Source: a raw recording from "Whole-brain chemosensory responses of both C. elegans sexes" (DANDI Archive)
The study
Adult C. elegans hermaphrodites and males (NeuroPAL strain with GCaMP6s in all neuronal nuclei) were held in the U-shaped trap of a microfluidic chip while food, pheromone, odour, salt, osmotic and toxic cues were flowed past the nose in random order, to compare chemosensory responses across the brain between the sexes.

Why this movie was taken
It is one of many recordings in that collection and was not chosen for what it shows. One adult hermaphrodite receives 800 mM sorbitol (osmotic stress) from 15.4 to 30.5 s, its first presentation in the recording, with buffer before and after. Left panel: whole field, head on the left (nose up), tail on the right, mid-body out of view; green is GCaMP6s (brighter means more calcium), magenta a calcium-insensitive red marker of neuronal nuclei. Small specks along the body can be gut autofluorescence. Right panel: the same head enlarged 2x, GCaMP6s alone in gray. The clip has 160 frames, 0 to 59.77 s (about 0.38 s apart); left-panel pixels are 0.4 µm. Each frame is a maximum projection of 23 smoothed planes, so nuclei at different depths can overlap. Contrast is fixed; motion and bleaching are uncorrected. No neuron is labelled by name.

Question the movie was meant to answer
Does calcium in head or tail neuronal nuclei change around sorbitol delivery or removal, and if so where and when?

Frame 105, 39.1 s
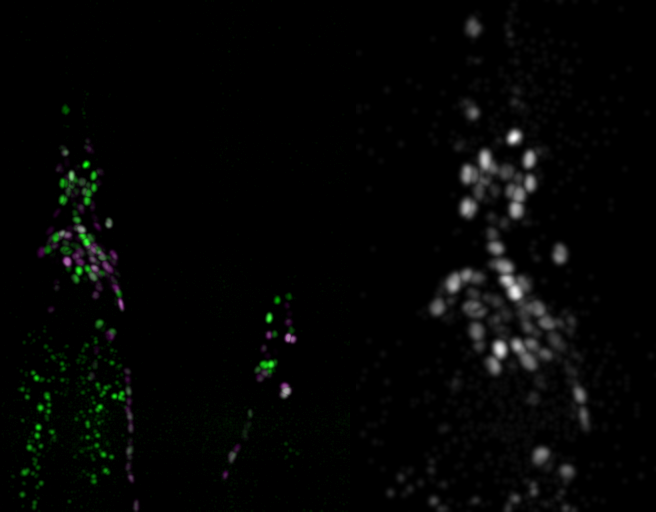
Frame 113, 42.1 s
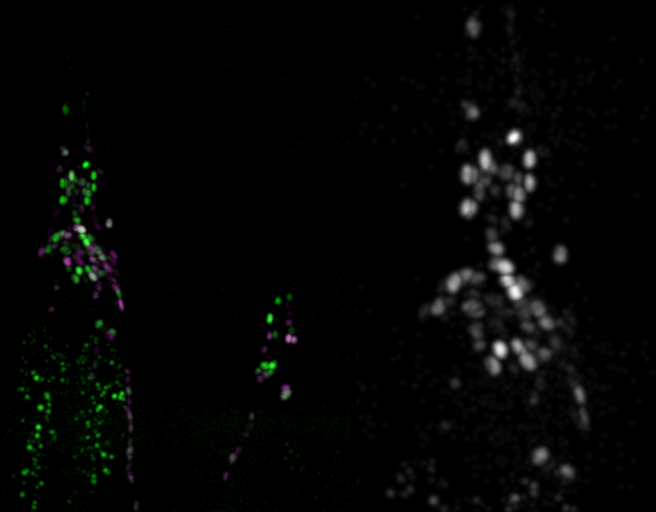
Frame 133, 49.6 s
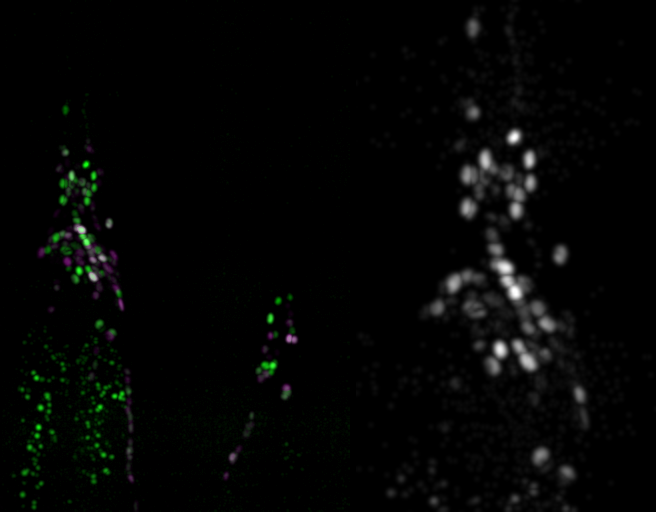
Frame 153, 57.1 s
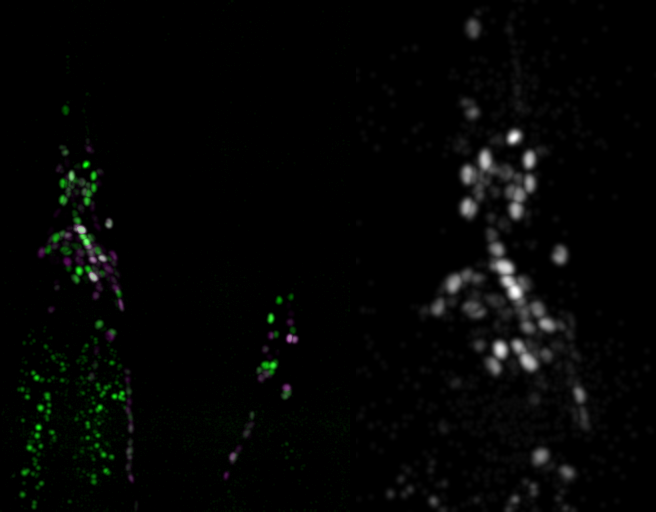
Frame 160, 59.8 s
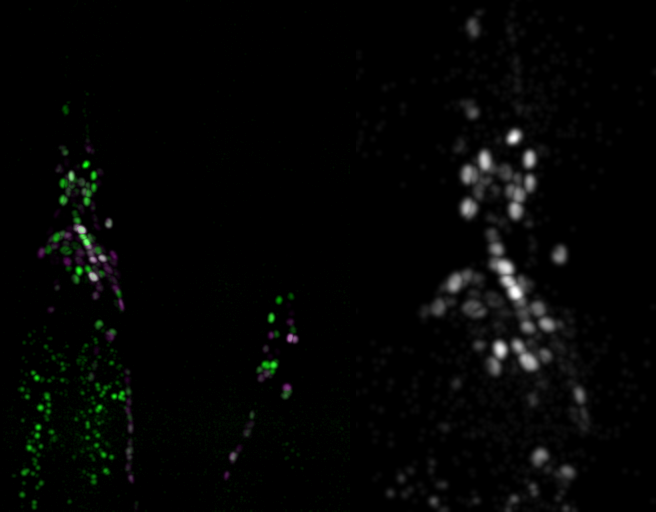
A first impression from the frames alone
One anterior neuron turns on late after sorbitol is removed and decays slowly. Earlier notes record that this neuron is flat through buffer and the whole pulse. It starts to rise at about 35 s, some 4.5 s after the scheduled return to buffer, gains more than ten-fold in the marker-labelled signal, peaks near 43 s and is still decaying at the end. The delivery responses came about 1 s after their switch, so slow fluid exchange alone explains the delay poorly unless washout is slower than delivery. Its course does not follow the network reversal at 39-50 s: it keeps rising while one group falls and decays while the other holds a plateau. It could be a rebound from inhibition, a detector of falling osmolarity or re-swelling tissue, or a cell released when another neuron (for example the declining dorsal arm cell) shuts off. The summary reports a similarly placed cell after removal in one of two other sorbitol worms and after 450 mM NaCl, but none with food or 100 mM NaCl, which would suit a signal for the end of strong osmotic stress. One pulse cannot exclude coincidence, because the onset falls at the peak of the network state.

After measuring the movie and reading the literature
One head neuron fires after osmotic stress ends
In three of four worms given strong sorbitol or salt, one similarly placed nerve cell at the front upper side of the head stayed quiet during the stress and switched on about 4 to 5 seconds after it was washed away, whereas no such event was seen in the two worms given weak salt or food.

A worm held in a channel was given 15 s of strong sorbitol. One neuron just ahead of the anterior head group, on the dorsal side, stayed flat through buffer and pulse. It began to rise 3.6-3.7 s after buffer returned, peaked about 12 s after and was still decaying at the end. The first reader's observation is right; its explanations are mostly untested.

What is missing comes first. No buffer-to-buffer switch, repeated pulse, flow dye, cell name or mutant was available. One of the four osmotic worms does not support the claim: its rise is tiny, starts at once, is absent in green and is smaller than chance-window gains in the same movie.

One correction matters. The magenta channel, captioned as calcium-insensitive, holds the large stimulus-locked changes; green follows with a slope near 0.13, as bleed-through would. I infer swapped labels. The gain is 13-fold in magenta and about 2-fold in green.

The useful result is repetition. I asked where, in each anterior head, brightness after removal most exceeded everything before. In this worm, a second sorbitol hermaphrodite and a 450 mM NaCl male, the answer was the same dorsal anterior spot, and no other cell there passed the threshold. In the 100 mM NaCl and food worms nothing exceeded earlier values by more than about 10%. Onsets were 3.6, 4.6 and 5.0 s and peaks 12.0, 12.4 and 13.9 s after removal.

Could the projection have made it? A touching nucleus dims as this one brightens in the main movie, so a small roll was a concern. Green corrected for bleed-through is nearly flat at the cell in two worms and falls in the third, while magenta rises 6-13-fold; a nucleus entering the stack should brighten in both. Overlap of a left-right pair cannot be excluded, and each clip is one minute of a longer recording.

Chance overlap with spontaneous brain state is unlikely: in the second sorbitol worm few other cells change, yet this one fires. The delay is less secure. In two worms a ventral cell follows each switch within 1.5 s, leaving a lag of about 2.5-3.5 s. In the third no cell marks fast washout and the first ON changes took 4.6 s, so flow may explain that delay. Rebound, falling osmolarity, peptide relay and motor signals remain open.

The nearest work opened is the copper OFF response of tail neurons PHA/PHB, which needs unc-31. What is left as new is an anterior head OFF cell for osmotic stress, in 3 of 4 worms. The source paper could not be read and may plot it. Naming the cell from its NeuroPAL colours and aligning it to every sorbitol and high-salt removal would decide.

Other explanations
1. Coincidence with network state (about 10%). For: PC1 correlation 0.75 in the main movie and 0.64 in the salt movie. Against: in 20220403_h2 few cells change and PC1 simply drifts (r=-0.70), yet the cell fires; timing is matched in 3 of 3.
2. Slow washout as the whole delay (about 25%). Against: in 2 of 3 worms (main, salt male) a ventral anterior cell rises 1.1-1.5 s after delivery and begins to fall 1.1-1.5 s after removal. For: in 20220403_h2 there is no early marker, ON changes lag 4.6 s and the first OFF change is this cell at 4.9 s. A threshold on residue or tissue re-swelling is also open. This affects the delay, not the OFF response.
3. Depth roll or motion (about 5%). For: touching neighbour falls in the main movie, and in green in 20220403_h2 (1.39 to 1.21). Against: other neighbours mostly steady; bleed-corrected green flat in the main and salt movies (1.63 to 1.81; 0.36 to 0.37); in 20220403_h2 it falls, 0.59 to 0.40, opposite to a nucleus coming into focus.
4. Motor, head-bend or proprioceptive signal on release from stress (about 25% as the cause of a real response). Untested.
5. Rebound from inhibition: no clear dip in the pulse in the main worm or 20220403_h2; a slight dip in the salt worm (1.2 to 0.93, SD 0.2). Untested.
6. Disinhibition by the declining dorsal arm cell: untested.

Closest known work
Nearest, PMC5307315 (opened, passages): PHA/PHB tail neurons fall in copper and rise on copper removal; the OFF response needs unc-31 and tax-4, not unc-13. Same: an OFF calcium rise after an aversive cue. Differs: tail cells, copper, visible inhibition during the cue; hyperosmotic glycerol gives these cells calcium transients during stimulation. Left as new: an OFF cell in the anterior head for the end of strong osmotic stress, with two solutes.
PMC10050701 (opened, passages): ASH/ADL/RIM circuit in hyperosmotic avoidance; silencing AWC, ASE, ASG, AQR or PQR reduces avoidance; cites URX for internal osmotic upshift. Same stimuli class; no delayed anterior OFF cell in the passages read.
PMC13661047 (opened, passages): whole-brain ON and OFF sensory clusters to bacteria. Differs: food cue, no osmotic stimulus.
PMC6062085 (not opened; abstract opening): model of ASH calcium transients.
PMC12633729 (not opened; abstract): shifts to and from hyperosmotic media and egg laying.

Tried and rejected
Raw green alone gives a change that mixes with the touching neighbour; a two-Gaussian fit and the magenta channel resolved it. Network components: three explain 70% of the trace and five 93%, but smooth 60 s traces fit easily, so little weight. Fourth osmotic worm first read as a weak repeat, then dropped because green did not rise and pseudo-switch gains were larger. The pseudo-switch test: in the salt male the largest pseudo gain (5.16, the ventral ON cell) equals the post-removal gain (5.15), so gain size alone does not separate the two; place and timing do. Its windows mostly include the real pulse. Control homologue not securely placed, so the whole anterior box was tested. In the 100 mM NaCl worm a dim cell at (102,60) moved from 0.4 to 0.6 starting in the pulse. The 595 'cells' of the food movie in a check are a background-threshold failure; that PCA is not used. No identity was assigned (a check gave no match).

